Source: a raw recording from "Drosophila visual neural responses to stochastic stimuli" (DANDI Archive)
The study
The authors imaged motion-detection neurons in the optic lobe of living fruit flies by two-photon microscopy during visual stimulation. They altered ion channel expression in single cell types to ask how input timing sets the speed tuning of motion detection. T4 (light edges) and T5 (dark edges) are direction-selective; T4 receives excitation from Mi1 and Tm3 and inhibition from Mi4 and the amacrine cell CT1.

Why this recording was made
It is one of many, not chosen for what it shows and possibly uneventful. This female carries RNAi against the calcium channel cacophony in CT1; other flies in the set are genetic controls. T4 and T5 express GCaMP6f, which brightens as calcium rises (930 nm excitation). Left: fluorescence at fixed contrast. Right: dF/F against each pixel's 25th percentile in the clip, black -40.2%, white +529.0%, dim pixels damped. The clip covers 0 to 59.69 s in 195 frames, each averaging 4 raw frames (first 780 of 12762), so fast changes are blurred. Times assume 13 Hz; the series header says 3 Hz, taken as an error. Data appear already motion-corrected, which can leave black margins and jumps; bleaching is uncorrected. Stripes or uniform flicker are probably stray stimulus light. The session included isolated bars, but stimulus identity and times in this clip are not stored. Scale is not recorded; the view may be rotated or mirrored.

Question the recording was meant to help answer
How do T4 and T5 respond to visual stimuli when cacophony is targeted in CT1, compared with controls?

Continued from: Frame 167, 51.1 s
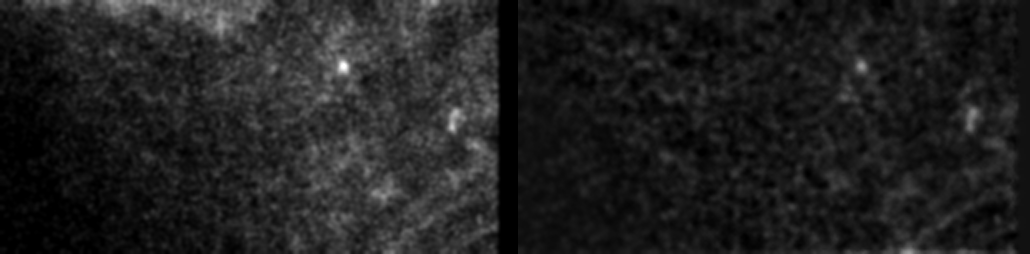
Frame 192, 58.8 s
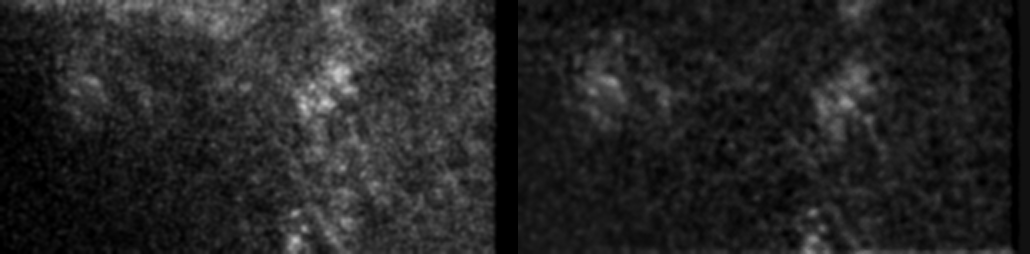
T4/T5 neurites go quiet again for several seconds, then groups across the neuropil become active almost together. The short process seen at 51.1 s is gone by 52.3 s, while the tiny spot outlasts it and fades by about 54.8 s. An oblique strand is lost over the same period, so a focus shift may explain part of that fading.

After near-baseline dF/F at 56.3 s, patches appear by 57.5 s in the dim flank, the centre and at the tissue edge. By 58.8 s the edge cluster still holds its place, one dim-flank patch has strengthened while its neighbour weakens, and a faint central site has become a strong, speckled cluster. Fresh depolarisation and calcium entry at fixed sites probably explain this better than sideways motion, as the margin barely shifts.

This closely repeats the response at 8.6 to 9.8 s, about 49 s earlier: the same edge and central clusters and flank patches return in nearly the same order. The background glow makes the same small step, from 57.2 s. The stimulus has probably started a new cycle, which makes spontaneous activity an unlikely cause. T4/T5 stay excitable and reproducible late in the clip, which does not isolate a CT1 effect.

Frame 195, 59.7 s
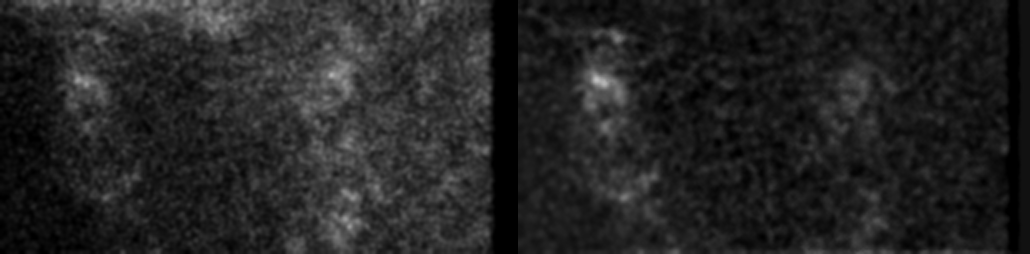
T4/T5 neurites activated together at 58.8 s recover at different rates, then the dim-flank group switches on again in the last averaged frame. That group dims by about half by 59.4 s, while the central cluster fades more gradually and is still raised at 59.7 s. The edge cluster, already weak, changes little. Drive probably ends sooner at some sites than at others, and calcium clearance follows.

At 59.7 s a bright, arched cluster appears near the earlier dim-flank site, with weaker patches along the flank on either side that were faint at 59.4 s. The same arched group lit up at 11.1 s, also about a second after the central cluster's peak, and it then began the first travelling wave. The background glow again takes its second step in this frame. A light edge probably enters these receptive fields once more, depolarising the neurites and opening calcium channels. The tissue margin moves inward slightly, but a chance return to focus would hardly recreate both the place and the timing. The recording ends before a second passage can confirm this, and nothing here isolates a CT1 effect.

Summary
T4 and T5 neurons compare differently timed inputs to detect the direction of light-edge and dark-edge motion. Excitation depolarises them, calcium enters, and GCaMP6f brightens; when drive ends, calcium is cleared and the signal falls.

The population stayed mostly near baseline until about 8.6 s, when fixed sites lit up together. Four travelling waves then crossed the neuropil. Two ran from the dim flank to the centre (11.4 to 12.9 s and 23.7 to 25.2 s), and two ran back (34.2 to 35.7 s and 46.5 to 48.0 s), each taking about 1.5 s. Between waves some sites stayed active, chiefly the edge group, and the tissue was quiet near 28 s and 56 s. From 57.2 s the opening sequence began again.

A uniform glow, probably stray screen light, rose with the first and third waves and fell with the second and fourth. A wide bright bar moving one way and then the other would explain this, its light edge driving T4 and its dark edge T5. The glow adds roughly a third to dF/F in the dim flank. Tissue movement, perhaps in depth, confounds some changes, including 14.5 to 17.5 s and 50 to 53 s.

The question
The movie answers the question only in part. In this CT1 cacophony-RNAi fly, T4/T5 neurites still respond in retinotopic order to both directions of travel, and the opening response repeats after about 49 s. The four waves show this best.

Clips from three control flies help. Two show all four waves at nearly the same times, in alternating directions, and the third shows three clearly. Two other knockdown flies also respond at these times, one of them clearly only to the first and third waves. So the waves are stimulus-driven, and knockdown does not abolish them. The flies differ in plane and labelling, so response size, timing and tuning cannot be compared. The stimulus log is absent, knockdown is unmeasured, T4 and T5 cannot be separated, and averaging blurs timing. Direction selectivity and speed tuning cannot be measured.

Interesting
1. Direction reverses after two waves, and waves within each pair are about 12.3 s apart. In the centre, the fourth wave uses a pattern unrelated to the first, so partly different neurites, perhaps another layer, may prefer that direction or a dark edge. The order is certain, the cell identity a guess. Align it to the stimulus log, then map each site's preferred direction and contrast.

2. The edge group stays raised or relights at 13.5 to 17.2, 20.0 to 22.2 and 39.7 to 45 s, always while the glow is high. It could be a tonic response to light or repeated input; movement in depth could contribute. Confidence is moderate for the recurrence, low for the cause. Image several depths with a calcium-insensitive red marker during steady light, in knockdown and control flies.

3. The pattern at 57.5 to 59.7 s matches 8.9 to 11.1 s site by site. This is fairly clear and means single neurites respond reliably across stimulus cycles. Average the whole recording over cycles to compare response reliability and decay between knockdown and control flies.

